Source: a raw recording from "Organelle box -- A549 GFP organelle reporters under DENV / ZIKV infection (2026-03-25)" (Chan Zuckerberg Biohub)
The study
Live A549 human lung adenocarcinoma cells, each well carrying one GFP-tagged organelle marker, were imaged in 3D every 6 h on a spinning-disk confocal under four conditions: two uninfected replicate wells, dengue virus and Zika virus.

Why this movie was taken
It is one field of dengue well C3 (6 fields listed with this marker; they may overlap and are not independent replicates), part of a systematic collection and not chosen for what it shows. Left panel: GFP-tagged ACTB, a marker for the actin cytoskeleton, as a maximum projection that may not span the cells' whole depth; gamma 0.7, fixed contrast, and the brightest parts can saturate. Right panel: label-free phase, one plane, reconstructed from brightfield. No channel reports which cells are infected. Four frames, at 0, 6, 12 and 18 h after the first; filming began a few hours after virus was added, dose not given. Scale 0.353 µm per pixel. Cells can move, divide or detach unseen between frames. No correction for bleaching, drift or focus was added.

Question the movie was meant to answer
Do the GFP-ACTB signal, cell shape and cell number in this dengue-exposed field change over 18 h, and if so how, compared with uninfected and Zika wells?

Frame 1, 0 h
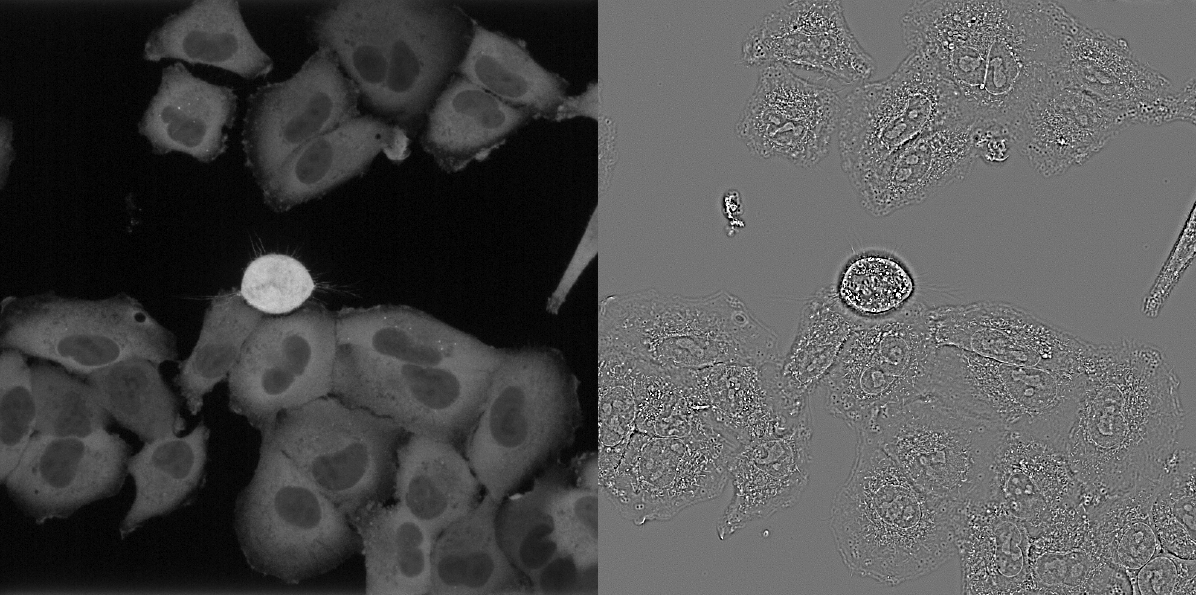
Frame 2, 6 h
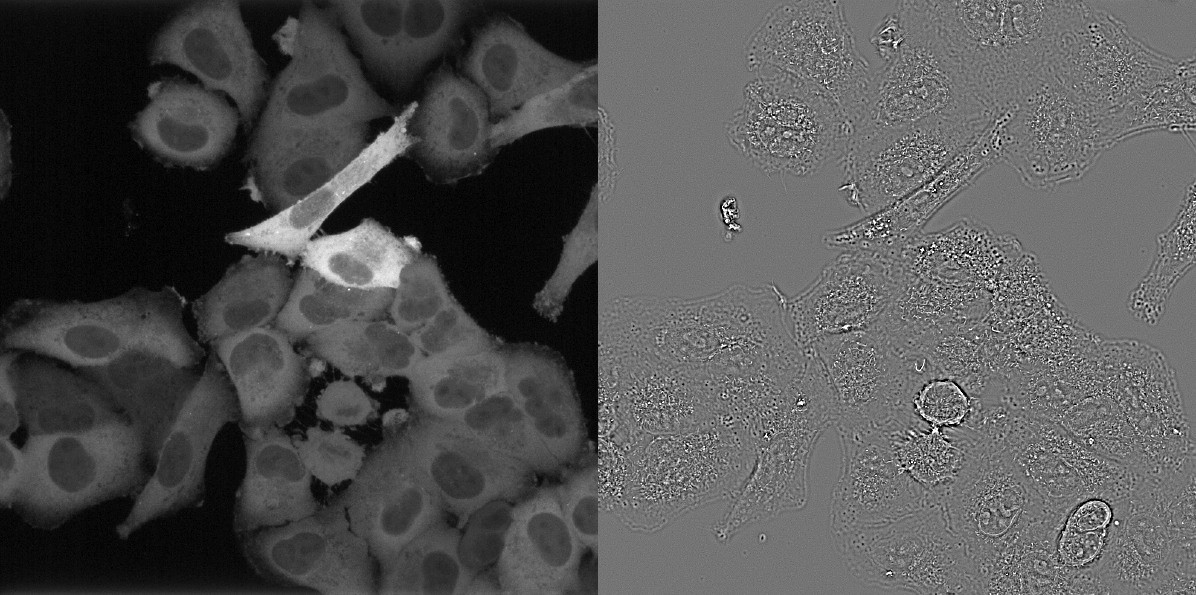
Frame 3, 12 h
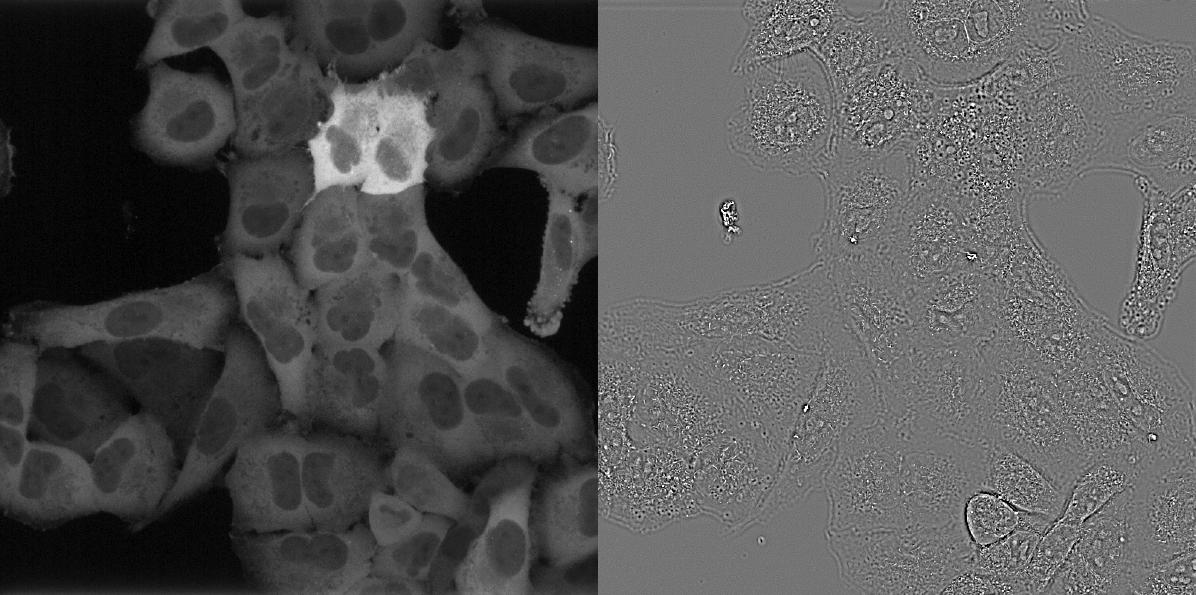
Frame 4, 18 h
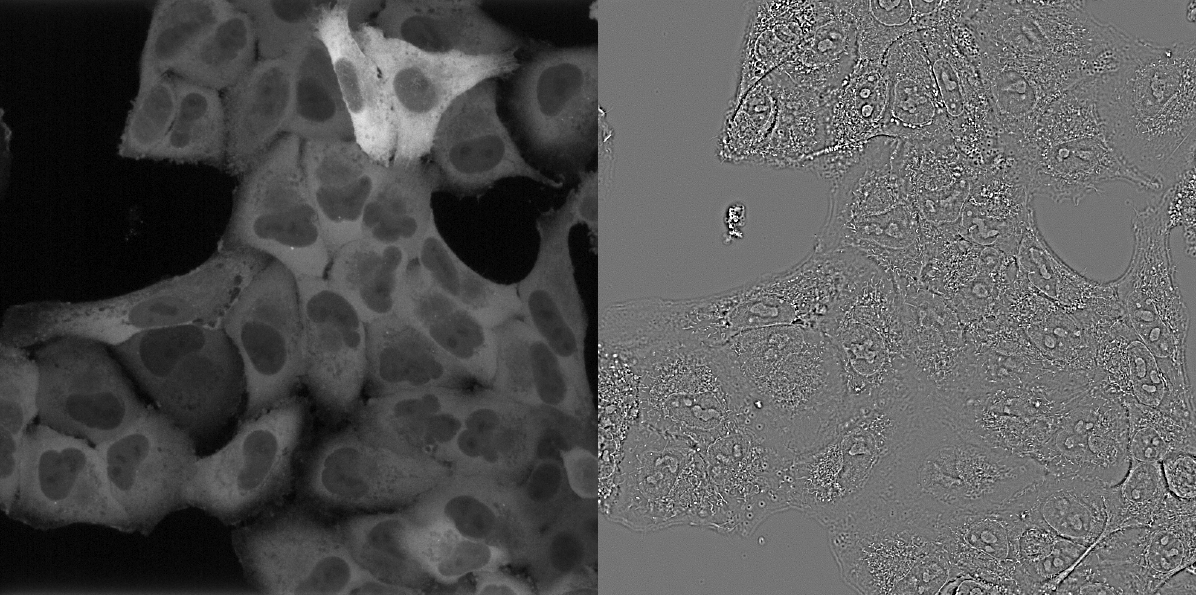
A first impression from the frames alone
Rounded GFP-ACTB-poor juxtanuclear areas become common and sit in the concavity of bent nuclei. Seen: cells that were nearly uniform at 0 h acquire a rounded, partly GFP-ACTB-depleted area beside the nucleus. By 18 h it is in most scorable bridge cells, usually one per cell, with the nucleus curved around it. The earlier count rose from 1 of 12 to 9 of 13, and the areas were less common in the uninfected and Zika fields scored. Known: flaviviruses gather ER into perinuclear replication compartments. Inference: densely packed membrane excludes cytosolic actin, so the actin marker would give an unlabelled negative image of a viral compartment. Enlarged Golgi, a lysosome cluster or local thinning would look alike. Scoring was by eye in one well.

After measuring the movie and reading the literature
Dengue-exposed cells gain actin-poor patches beside nuclei
After 18 hours, 21 of 29 scored cells in one dengue-exposed well, against 5 of 41 in two uninfected wells, had a rounded patch beside the nucleus holding less of the green actin marker; it may be the membrane-packed compartment where the virus is known to replicate, but no viral stain tested this.

What decides the cause is missing: no viral stain, organelle marker, 3D stack or second dengue well. Two parts of the finding also failed. Nuclei are not measurably more bent (solidity 0.90 dengue, 0.91 uninfected at 18 h), nor does depletion track nuclear shape. A rise at 6 h is not separable from control (6 of 15 against 3 of 14).

What remains is clear by eye. GFP-ACTB is mostly diffuse in these A549 cells. By 12 and 18 h many dengue-exposed cells show a rounded, soft-edged area beside the nucleus, darker than cytoplasm and usually paler than nucleus. Eight hand-picked areas held 58-73% of nearby cytoplasmic signal, and two paler ones 85-93%.

In shuffled, label-hidden crops no nucleus was a clear positive at 0 h (0 of 13 dengue, 0 of 20 uninfected). At 12 h it was 12 of 17 against 1 of 17. At 18 h two separate samples gave 13 of 17 against 2 of 21, and 8 of 12 against 3 of 20; together 21 of 29 against 5 of 41. I had already seen the 18 h fields, so masking was incomplete. Counting ambiguous cells shrinks the gap to 23 of 29 against 15 of 41, and the fresh sample alone then gives P=0.075. The second dengue field, from the same well, was weaker (7 of 12).

An automated measure agrees when pooled at 18 h (75% against 41%), and in crowded surroundings (76% against 38%). It also counts against the reading: uninfected cells score higher than dengue cells at 0 h (45% against 22%), and some control fields reach 62-70%.

Could the projection have made it? A projection of few planes might show thinning or an out-of-focus nuclear lobe as a grey patch. That cannot be excluded per cell, but control movies processed alike show it seldom.

The leading explanation is the known flavivirus compartment. The nearest paper opened, PMC10754076, describes perinuclear concentrated ER of 50-300 µm2 with viral proteins and dsRNA, and says dengue makes it too; six areas outlined here were 40-207 µm2. That crowded membrane keeps diffuse actin out is inference. A Golgi or lysosome cluster, an aggresome-like cluster or a well effect could look alike. A Zika study reports F-actin gathering round the nucleus instead. New, if right, is only the negative image in a diffuse actin tag, in one well.

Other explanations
1. Golgi or lysosome cluster, enlarged or more visible with crowding or culture time (about 0.18). For: strict look-alikes in 5/41 uninfected nuclei, 15/41 with ambiguous; crowding correlation in DENV. Against: crowded uninfected surroundings stay at 38% v 76%.
2. Aggresome-like stress cluster without replication compartment (about 0.12). For: Zika and West Nile vesicles in A549 become an aggresome-like cluster at one side of the nucleus, so this may be the same structure as the leading view. Against: nothing here separates them.
3. Well effect unrelated to virus (about 0.06). One dengue well; not excludable. Against: absent at 0 h (0/13).
4. Projection, thickness, focus or overlapping nuclear lobe (about 0.04). Maximum projection of few planes could show local thinning, or a nuclear lobe out of focus, as a grey patch; not testable without the stack. Against: bright cytoplasm adjoins it, and a uniformly processed set of control movies shows it seldom. Likely explains a few crops.

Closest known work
Nearest: PMC10754076 (opened passages): large perinuclear ER compartments, 50-300 µm2, with NS proteins and dsRNA; dengue stated to do likewise (supplementary S2B-E, not seen). Left as new: the area seen as a negative image in a diffuse actin tag, in A549 cells.
PMC13288479 (opened passages): Zika and West Nile vesicles cluster on one side of the nucleus in A549, aggresome-like; other viruses, antibody stains.
PMC9640912 (opened passages): live dengue, perinuclear ER signal rises; U2OS, ER reporter.
PMC13517270 (opened passages): Zika compartment adjacent to nucleus.
PMC10766649 (opened passages): F-actin gathers round the nucleus after Zika infection (phalloidin), the opposite direction; this tag is mostly diffuse and the virus differs.
PMC12968617, PMC11891074 (not opened, abstracts): vimentin and cytoskeletal cages.

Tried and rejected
Area-closing map: breaks in open islands and beside bright neighbours. Automated sector metric: pooled support, but high in uninfected cells at 0 h (45%), so not used alone. Outlining leaked in 3 and failed in 1 of 10. Cytoplasm points for cells D and J in a check were unsuitable and moved. Phase: no boundary matching the areas could be made out by eye in the single plane. Increased nuclear bending: not supported. Crowding as full explanation: not supported at 18 h.

